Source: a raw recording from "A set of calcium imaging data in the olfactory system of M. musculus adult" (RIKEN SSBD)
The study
In vivo two-photon GCaMP imaging of the adult mouse olfactory system (sensory neurons, their axon terminals in glomeruli, mitral/tufted cells), comparing activity during nasal airflow and during odors at several dilutions.

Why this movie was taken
It is one of many recordings, not chosen for its content, and may be uneventful. The mouse is tracheotomized, with artificial sniffing, one cycle per 0.6 s (inferred). GCaMP3 (brighter when calcium rises) is in mitral/tufted cells, probably dendrites in glomeruli (inferred). Odor: 'Hex' (hexanoic acid or hexanal) 1:100, read from the file label, for 12 s. Stimulus times are not recorded; onset near 55 s is inferred from sampled trials of this series, so offset would be near 67 s. Both panels show the same 429 x 24 µm strip, 0.66 µm per pixel. Top: fluorescence, lightly smoothed. Bottom: dF/F against the 48-53 s mean, 4 µm blur: black no change, red +30%, yellow +80%, white +150% or more, blue -25%, cyan -50%. 264 frames, 0.106 s apart, each the mean of 3 scans, cover 48.0-75.8 s of 81 s. Detector offset not subtracted; no motion or bleaching correction. No structure is labelled.

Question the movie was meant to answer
Does calcium in this strip change around the odor period or with the sniff cycle, and if so where, when and in which direction?

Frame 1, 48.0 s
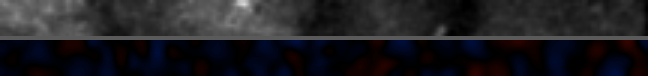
Mitral and tufted cells, the output neurons of the olfactory bulb, carry the GCaMP3 here. Each typically sends one apical dendrite into a single glomerulus, where sensory axons expressing the same odorant receptor release glutamate onto its tuft. Depolarization and spiking let calcium into the tuft, while periglomerular and other local interneurons restrain it, so an odor can excite one glomerulus and suppress its neighbour. In other work, airflow alone also drives this pathway, since many sensory neurons respond to mechanical pressure, and output cells often follow each sniff. With the mouse tracheotomized, the experimenter sets nasal airflow, so the trial can ask what hexanoic acid or hexanal adds to that rhythm.

The strip probably crosses several glomeruli: two brighter stretches of textured neuropil, roughly 60 to 110 µm wide, and dimmer stretches are set apart by dark gaps that could be interglomerular tissue or vessels. The small brightest spot may be a cell body or a thick dendrite; resting brightness reflects GCaMP3 expression as much as calcium. The network appears to be at its pre-odor baseline, because weak rises and falls are mottled across the strip without following these compartments, as expected from noise. One frame cannot reveal sniff coupling.

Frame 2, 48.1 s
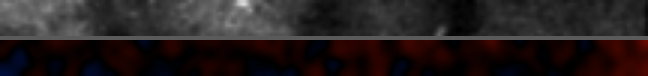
The mitral and tufted cells still appear to be at pre-odor rest, about 7 s before the inferred onset. Over 0.1 s the mottled rises and falls gave way to a faint, mostly positive shift along much of the strip, well under +30%, while the glomerular neuropil itself looks unchanged. The rise does not pick out either bright stretch of neuropil. It also covers dim tissue and dark gaps and is strongest at the dim far end, where small changes in light give large fractional ones.

A shared airflow-driven input could lift calcium in many tufts at once, and 0.1 s is a sixth of a sniff cycle, so a sniff-linked rise remains possible. Slight brain movement, out-of-focus neuropil or a common change in detected light would look similar. Only recurrence every 0.6 s, preferably stronger in particular glomeruli, would favor sniff coupling.

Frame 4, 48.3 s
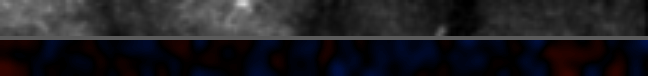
The mitral and tufted cells show no lasting calcium change, and no glomerulus stands out. The faint shared rise broke into a mixed pattern and then, within about 0.2 s, into a weak, mostly negative one of no more than a few percent, while the two bright neuropil stretches kept their texture and brightness. The swing again crosses dark gaps as well as neuropil. At the dim far end, where the rise had been strongest, it faded and partly reversed.

Because the swing is shared by tissue that differs so much in resting fluorescence, slight brain movement or a common change in out-of-focus light is at least as likely as calcium in particular tufts. Speed alone does not exclude calcium: GCaMP3's slow decay would shrink a sniff-driven ripple without abolishing it, and half a cycle is about 0.3 s. Less than one cycle has passed, so its phase is unknown.

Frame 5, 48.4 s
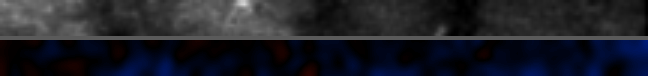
The mitral and tufted cells still show no glomerulus-specific response. The weak negative shift has persisted for a second frame and become more even across the dimmer half of the strip, at about −2 to −3%, while the two bright neuropil stretches keep their texture and show a mix of faint rises and falls. The dip is deepest at the dim far end, near −6%. Because it also crosses the dark gap, local inhibition of one glomerulus is an unlikely cause.

The shared signal has now gone from mostly raised to mostly lowered in about 0.3 s, half a sniff cycle, which keeps a small airflow-driven calcium ripple possible. Slight tissue movement or a common light change, perhaps itself paced by airflow, explains the pattern equally well. A sniff-locked signal should rise again near 48.7 s.

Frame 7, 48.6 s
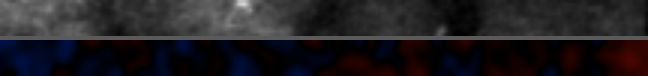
The mitral and tufted cells still show no response confined to a glomerulus, but the weak swing has turned upward in the dimmer half of the strip. The dip broke into patches within 0.1 s. By 48.6 s, most of the dim half was slightly raised, most strongly at the far end, where the dip had been deepest. The bright neuropil stretches kept their texture, and the first is mostly slightly lowered, so the strip no longer shifts as one.

This return, about 0.5 s after the earlier rise, comes near the time I predicted for a sniff-locked signal. One recurrence cannot establish a rhythm, and the change is well under +30%, close to frame-to-frame flicker. Dim-end tufts could be receiving airflow-driven input that the first bright stretch lacks. However, small tissue shifts, probably paced by airflow, or noise magnified where baseline light is low would also favor that end. Several more cycles are needed to separate these.

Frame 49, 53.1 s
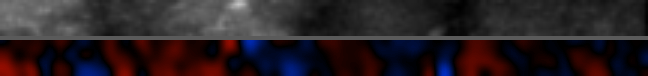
The mitral and tufted cells remain at pre-odor rest, but a faint rhythm at the imposed sniff rate now runs through the whole strip. Since 48.6 s the weak swings have kept returning about every 0.6 s, by roughly ±1.5–2.5% in most tissue and ±5% at the dim far end. They rise nearly together in both bright stretches, the dim stretch and the dark gap. In other work, many output cells do lock to airflow without odor (PMC7378796). Here, however, the absolute swing is of similar size in bright neuropil and in the dark gap, so most of it is probably out-of-focus light or airflow-paced movement and focus change, with any calcium component of individual glomeruli unresolved.

At 53.1 s the tissue also jolts. The brightest spot and the small process beside the dark gap are displaced about 3–4 µm toward the brighter end of the strip, pairing a rise on one side of each with a fall on the other; the process may also have slipped partly out of focus. These patches, about +30% to −25% or slightly beyond, therefore mostly reflect displacement, not excitation of one tuft beside inhibition of another. The animal's own breath, a heartbeat or a twitch could cause such a jolt. No glomerulus has acquired a lasting calcium change.

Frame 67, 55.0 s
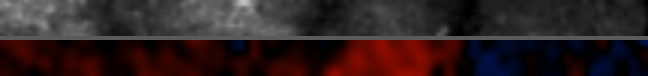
The mitral and tufted cells now show the first rise that looks like a glomerular response. Within about 0.1 s, calcium appears to climb by roughly 15% across a dim stretch about 70 to 90 µm wide, between the second bright neuropil stretch and the dark gap. That width suits one mouse glomerulus, so the dim half is probably not one compartment as I had treated it. Both bright stretches rise by only about 5%, within reach of the airflow-paced ripple, and tissue beyond the gap stays unchanged or slightly lowered, so a shared change in light is unlikely.

After its jolt the tissue swung 2–3 µm the other way by 53.9 s and still lies about 1 µm from its resting place. Displacement should pair rises with falls, however, whereas this stretch rises as a whole; a focus change is harder to exclude.

The timing fits the inferred odor onset. Probably, sensory axons sensitive to this odor are releasing glutamate onto these tufts, although airflow or a spontaneous burst could also do so. Persistence or growth over the coming sniffs would support an odor response.

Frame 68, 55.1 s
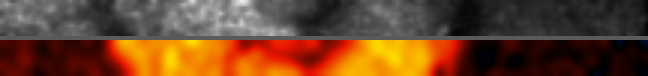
The mitral and tufted cells now show strong calcium entry in two separate territories, making a glomerular response much more convincing. The dim territory climbs from about +15% to +60–70%, and a second territory, barely raised at 55.0 s, reaches about +60% within 0.1 s. This second one spans roughly 75 µm, from inside the dim band after the first bright stretch up to the brightest spot. It therefore covers only part of the second bright stretch, plus neuropil that was dim at rest; I keep that name for it. Resting fluorescence evidently does not mark glomerular borders, as expected if it mainly reflects GCaMP3 expression. Neuropil between the territories, including the brightest spot, rises less, to about +40%, perhaps through weaker input or scattered light.

The response stops sharply within the dim band on one side and near the dark gap on the other, with about +10% or less beyond. Such borders make movement, focus or shared light poor explanations. Sensory axons with suitable receptors are probably releasing glutamate onto these tufts, where spikes and voltage-gated channels admit calcium. The dim territory's slight lead, also seen in other trials, may reflect stronger or earlier input.

No pre-odor swing approached this size, so odor is likelier than airflow alone; repetition with later sniffs is still untested.

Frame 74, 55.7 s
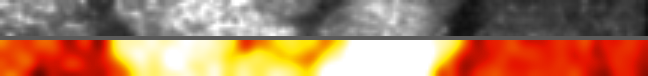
The mitral and tufted cells now respond across several territories, each on its own time course. In the second bright stretch, calcium peaks at about +130%, with a core near +150%, at 55.3–55.4 s, sags to about +100% by 55.6 s, then climbs again at 55.7 s. That second rise comes close to one sniff after the first, as expected if each sniff delivers a fresh odor pulse to the sensory axons, though one repeat is not yet a rhythm. The dim territory instead approaches or passes +150% by 55.4 s. Its raw fluorescence, which is not limited by the dF/F scale, keeps climbing to 55.7 s without the 55.6 s sag. Its tufts are therefore probably driven through the whole sniff, although GCaMP3 nearing saturation could also flatten a pulse.

The earlier quiet on both flanks was delay: the first bright stretch peaks at roughly +35–60%, then partly relaxes, while tissue beyond the gap climbs slowly to about +30–35%. Scatter alone should fade with distance, yet tissue just past the gap rises no more than tissue farther on. Later or weaker input is therefore plausible, although out-of-focus neuropil could contribute.

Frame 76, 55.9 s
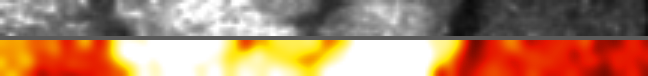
The second bright stretch completes a second surge of calcium. Its tufts climb from about +130% at 55.7 s to +150% or more across most of their core by 55.8 s, then hold there at 55.9 s. This comes about 0.5 s after the first peak, compatible with the 0.6 s sniff cycle given frame spacing and a capped scale. Each sniff probably brings another volley of glutamate from the sensory axons, adding to calcium and GCaMP3 signal not yet decayed from the first, though two surges still do not prove locking to airflow.

The first bright stretch rises again alongside, to roughly +60% at its outer end, while its side nearer the strongly active tufts stays near +40%. Scattered light should favor the nearer side, so those outer tufts probably receive input of their own. Tissue beyond the dark gap stays near +30% with only flicker, so it shows no matching second surge. Nor does the dim territory: its raw fluorescence, free of the dF/F cap, eases slightly from its 55.7 s maximum while the bright stretch surges. Its drive is probably sustained between sniffs, or its indicator is too near saturation to register another volley.

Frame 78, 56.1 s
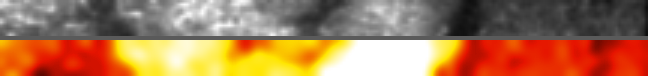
The second bright stretch now passes from calcium entry to recovery. Its tufts fall from about +150% at 55.9 s to about +110% over most of the core by 56.1 s, while the neuropil keeps its shape and position, so movement is an unlikely cause. Between sniffs, the sensory axons probably release less glutamate, letting pumps and buffers clear calcium. Calcium clearance and GCaMP3's own decay could account for this fall, so active inhibition by periglomerular cells is possible but not required.

The outer end of the first bright stretch relaxes alongside, from about +60% to +50%. This second decline follows the sag near 55.6 s by about one sniff, strengthening the case for airflow pacing; a third surge peaking near 56.4–56.5 s would strengthen it further.

The dim territory stays near or above +150%, and its raw fluorescence drifts slowly down from the 55.7 s maximum without a trough matching the bright stretch's. Its tufts are therefore still loaded with calcium through the sniff. Tissue beyond the gap holds near +30%, still without clear pulses.

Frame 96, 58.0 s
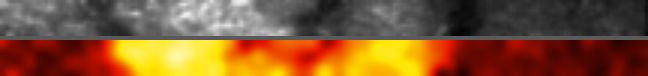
The output cells now separate an early drive from one that persists. In the dim territory, calcium falls from above +150% at 56.1 s to about +80–90%, and tissue beyond the gap falls from +30–35% to about +10%. The second bright stretch instead still troughs near +100%, as at 56.1 s, so bleaching or a shared light change fits poorly. If the odor is still on, as inferred, receptor adaptation, weaker glutamate release and local inhibition could each be trimming input to the fading territories.

Airflow pacing also gains support. The second bright stretch surges to +150% or more at 57.6–57.7 s, about three sniff cycles after its 55.8–55.9 s peak, with troughs at 57.4 and 58.0 s. The dim territory, now below the cap, peaks in step near +120–130%, so its tufts are probably sniff-modulated too, on a falling baseline. Beyond the gap, calcium declines without a clear pulse.

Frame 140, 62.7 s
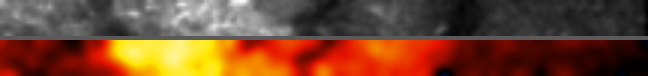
The output cells of the second bright stretch keep responding strongly about 7.5 s after the first rise, while those of the dim territory have lost much of their drive. Over one sniff, calcium in the bright stretch still swings from about +80% at 62.2 s to about +125% at 62.5 s, with a hotter core, only modestly below its earlier swings. In the dim territory, peaks have fallen from about +120% to about +55%, with a core near +70% and troughs near +30%; most of that fall came by about 60 s. If the odor is still on, a fall confined largely to one territory suggests that its sensory axons adapt faster or that local inhibition there is stronger. In other work, prolonged odor lowers glomerular output-cell signals mainly through reduced peripheral input (PMC4585128), but calcium imaging here cannot separate these.

Sniff pacing is now well supported: the 62.5 s peak comes 4.8 s after the one at 57.7 s, matching eight 0.6 s cycles. The dim territory's timing has also slid, from leading the bright stretch by up to 0.1 s near 57 s to trailing it by about 0.05 s, across many cycles and in other trials. Weaker sensory drive would delay spiking in this way. Beyond the gap, calcium is below about +10%; brief weak dips at the dim far end are not convincing inhibition.

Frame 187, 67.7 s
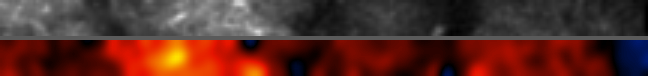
The output cells appear to reach the end of their odor drive. Through 66.7 s the second bright stretch kept surging every 0.6 s to about +125–135%, and the dim territory to about +55–70%. The next surge is weaker in the bright stretch, about +95% at 67.2 s, and missing from the dim territory, which drains from about +65% at 66.8 s to +12% at 67.7 s. The bright stretch has by then fallen to about +40%, with a warmer core. The same weak last surge and skipped beat occur near 67.3 s in three other trials, so chance or movement is a poor explanation. Sensory input has probably changed abruptly, as expected at the inferred odor offset.

Beyond the gap, a stretch about 90 µm wide instead climbs from roughly +10% to nearly +25% by 67.4 s, then eases, and the other trials do likewise. Its tufts may be released from inhibition or giving an off response; the repetition makes a focus change unlikely.

The tissue itself jolted 11–12 µm toward the brighter end at 64.2 and 66.9 s, each time returning to within about 5 µm in a few frames. About 2 µm remains at 67.7 s, so the paired rises and falls beside the brightest spot and small process are displacement, and the far-end dip is not convincing suppression.

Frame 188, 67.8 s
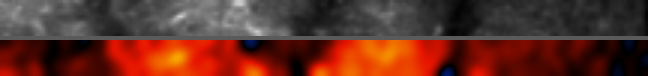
The output cells of the dim territory fire up again after skipping one sniff, with calcium jumping within 0.1 s from about +12% to +43% across a stretch roughly 70 µm wide. Its neuropil brightens in place and the rise stops at the dark gap, while tissue beyond eases to about +10%, so movement or a shared light change is unlikely. A step this fast suggests a synchronous volley of glutamate from its sensory axons, probably with bursts of spikes in the tufts. It begins just under two sniff cycles after this territory's previous surge began near 66.6 s, so the sniff clock has been kept and one beat was lost. The return at the same point in other trials makes a spontaneous burst unlikely.

The second bright stretch has not joined in; it keeps draining, to about +30–35% outside its warmer core. The two territories had pulsed together until 66.7 s, so this is a change in which glomeruli are driven, not merely a shift in their phase. Odor may still be arriving at a falling concentration that suits the dim territory's axons, or this could be release from inhibition, an off response or a response to airflow.

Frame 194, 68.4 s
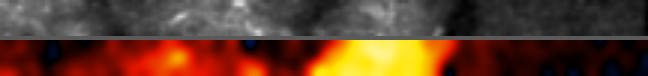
The output cells of the two main territories have now parted ways. In the second bright stretch, the surge due near 67.8-67.9 s never came: calcium drained from about +35% to about +20% by 68.2-68.3 s, with only a slight upturn at 68.4 s. Its sensory input has probably dropped sharply, as expected once odor stops. The small core that stays higher may be partly a displaced bright process.

The dim territory instead surged to about +70% at 67.9 s, with a core near +85%, sank to about +35% at 68.2 s, then jumped to about +90% at 68.4 s. Its pulses are back on the 0.6 s sniff rhythm and already exceed the +55% seen at 62.5 s. Its tufts may be rebounding as inhibition or receptor adaptation lifts, or responding to residual odor; airflow alone produced nothing comparable in the pre-odor frames. In other work, some mitral/tufted cells respond to a fall in odor concentration (PMC6397952), which would also fit. The brief far-end dip remains unconvincing as suppression.

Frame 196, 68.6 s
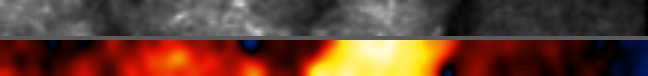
The output cells of the dim territory are driven harder with each sniff, just as the second bright stretch has largely lost its drive. The surge that had begun by 68.4 s carries most of the dim territory to about +100-120%, with a core near +150% at 68.5 s, then eases only slightly by 68.6 s. This peak comes 0.6 s after the one near 67.9 s, as airflow pacing predicts, but is clearly larger. Dwindling residual odor at a constant sensitivity should not give growing peaks, so recovery of adapted sensory axons or release from local inhibition is more likely, probably as odor concentration falls. Some calcium carried over from the previous sniff may add height.

The second bright stretch makes only a weak rise, to about +30% outside its small core, so it may keep a little airflow or residual-odor input. Scatter from the dim territory is a poor explanation, because tissue between them stays near +10%. Beyond the gap, tissue flickers around +10%, and the far-end dip, though wider, is in the dimmest tissue and remains unconvincing as suppression.

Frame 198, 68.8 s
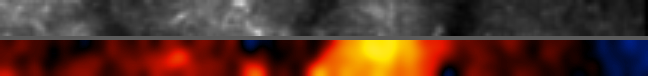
The output cells of the dim territory pass from calcium entry into recovery between sniffs. Across most of it, calcium falls steadily from about +100-120% at 68.6 s to +60-75% at 68.8 s, with a core near +80%, while its borders stay in place. Its sensory axons have probably paused between volleys, and a fall this gradual needs no more than calcium clearance and GCaMP3's slow decay; active inhibition could add to it. If airflow still paces this rebound, calcium should climb again near 69.0-69.1 s.

The second bright stretch's weak rise fades alongside, to about +15–20%, with only a small core higher, so both territories may still share a sniff rhythm at very different strengths.

At the dim far end, the dip deepens to just under −10%, as it did one sniff earlier near 68.2 s, and it had nearly vanished at 68.4 s. It therefore comes and goes with the sniff, much as this end already did before odor, now on a slightly lower baseline. Odor-evoked suppression is unlikely to explain that ripple. The lower baseline could come from the 1–2 µm of remaining tissue displacement or a focus change.

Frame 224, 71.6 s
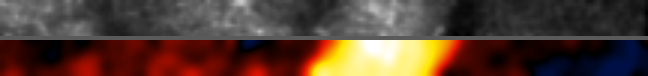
The output cells of the dim territory have settled into strong, sniff-paced activity about 4 s after the inferred odor offset. Pulse by pulse, peaks grew to about +130–140% at 70.3 s and have since begun to slip, to about +125–130% at 70.9 s and +115–120% at 71.5–71.6 s, with a smaller core still near +150%. Between the last two, calcium drains to about +70% at 71.3 s. The peaks stay on the 0.6 s rhythm, five cycles after 68.5 s, so airflow still times the drive, and the rebound has passed its maximum.

The second bright stretch has sunk to about +10%, yet it still pulses weakly with each sniff, by about ±5%, while tissue beyond the gap is near baseline. A general rise in excitability therefore fits poorly. Probably, high-affinity sensory neurons serving the dim territory, whose tufts also led at onset, still respond to residual odor after recovering from adaptation or depolarization block. Release from local inhibition could add to this.

The far-end dip breaks up at 71.5 s and partly returns at 71.6 s, still waxing and waning with the sniff, so it is not evidence of odor-evoked suppression.

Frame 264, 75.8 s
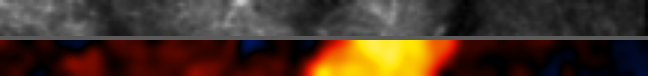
The output cells of the dim territory are still driven by each sniff about 9 s after the inferred odor offset, but the drive is now waning. Calcium drains from about +80-95% at 75.2 s to +35-50% at 75.5 s, then climbs back within about 0.2 s and begins to ease at 75.8 s. Peaks were near +120% at 71.6 s, and both peaks and troughs have since fallen. The 75.7 s peak falls about seven 0.6 s cycles after 71.5-71.6 s, so airflow still sets the timing.

Residual odor slowly clearing from the nose or tubing would explain this decline, with less glutamate released per sniff; fading disinhibition remains possible. Airflow alone is unlikely, because pre-odor sniffs evoked nothing comparable.

The second bright stretch still carries a faint pulse of its own, between about +5% and +12%, so its tufts probably keep a trace of airflow or residual-odor input. The far-end dip deepens to about −9% and relaxes to −2% within this one sniff, as its pre-odor ripple did. The tissue is by now back within about 1 µm of its resting place along the strip, so its lowered baseline may reflect focus or bleaching, and suppression remains unproven. The movie ends before the dim territory recovers.

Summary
Sensory axons carry odor information into glomeruli and excite mitral/tufted dendrites, whose calcium the GCaMP3 reports. Before 55.0 s the strip showed only a faint ripple of a few percent at the 0.6 s sniff rate, shared by all compartments, plus a tissue jolt at 53.1 s. At 55.0-55.1 s, calcium rose in two probable glomerular territories, the dim one leading slightly, and reached +150% in places by 55.4 s. The first bright stretch and tissue beyond the dark gap responded later and more weakly. Peaks then recurred every 0.60 s, so each sniff probably delivered a new glutamate volley. The dim territory at first stayed high through each sniff, showing clear pulses only from about 57 s. The bright stretch stayed strongly active to 66.7 s, whereas the dim territory declined to peaks of about +55% by 60-62 s, probably through receptor adaptation or local inhibition. Near 67.3 s the bright stretch gave a last, weaker surge and the dim territory skipped a beat. The bright stretch then lost nearly all its drive, while the dim territory resumed at 67.8-67.9 s, grew to +130–140% at 70.3 s and was still pulsing, though waning, at 75.8 s. Residual odor acting on recovering sensory neurons is a plausible cause.

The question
The movie answers clearly that calcium changes around the odor period, and that the main direction is upward. Frames at 55.0-55.4 s show the onset. The kymograph, through tissue beside the bright stretch, shows a raised, banded signal from about 55.1 to 67.5 s, close to the 12 s stimulus. Three other trials of this odor repeat the onset, the decline and the rebound. Sniff coupling during and after odor is strong: a 0.60 s rhythm of about ±25% in the bright stretch during odor and in the dim territory afterward, with only a faint pulse left in the bright stretch. It remains inferential without an airflow trace. Before odor the same 0.60 s rhythm is present, but at only ±1.5–2.5% (±5% at the dim far end). Its absolute size is similar in neuropil and dark gap, so shared out-of-focus light or movement may dominate. Beyond the gap it fades during odor in this trial, which a purely optical cause would not predict, so some airflow-driven calcium is possible. Suppression is unproven: the far-end dip waxes and wanes with the sniff, as that end did before odor, on a baseline only about 5% lower. Jolts of 11–12 µm at 64.2 and 66.9 s create other local rises and falls. Stimulus times are inferred, and no odorless control was available.

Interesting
First, the dim territory declines during odor, skips one sniff near its probable end, then rebounds (67.8-75.8 s) as the bright stretch falls silent. Its axons may be so sensitive that strong odor adapts or blocks them, with residual odor driving them as concentration falls. In other work, mouse bulb responses after odor offset are anticorrelated with those during odor (PMC13066794), and some mitral/tufted cells respond to concentration decrements (PMC6397952). The rebound is certain and repeats across trials; its cause is not known. Dilution series, a measured odor trace and imaging of the axon terminals would separate these.

Second, the dim territory's timing slides within the sniff, from leading the bright stretch by up to 0.1 s near 57 s to trailing by about 0.05 s after 60 s, as its response weakens. Weaker or adapted input that takes longer to reach threshold would do this. The shift recurs in other trials but is at or below one frame, so confidence is moderate; faster imaging aligned to recorded airflow would test it.

Third, tissue beyond the gap rose slowly at onset and again, to nearly +25%, at 67.4 s, just as the dim territory skipped its beat. The second rise occurs in all four trials, so movement is unlikely. It could be an off response, release from inhibition or out-of-focus neuropil. Confidence in the event is moderate and in its cause low; repeats with local inhibition blocked would help.

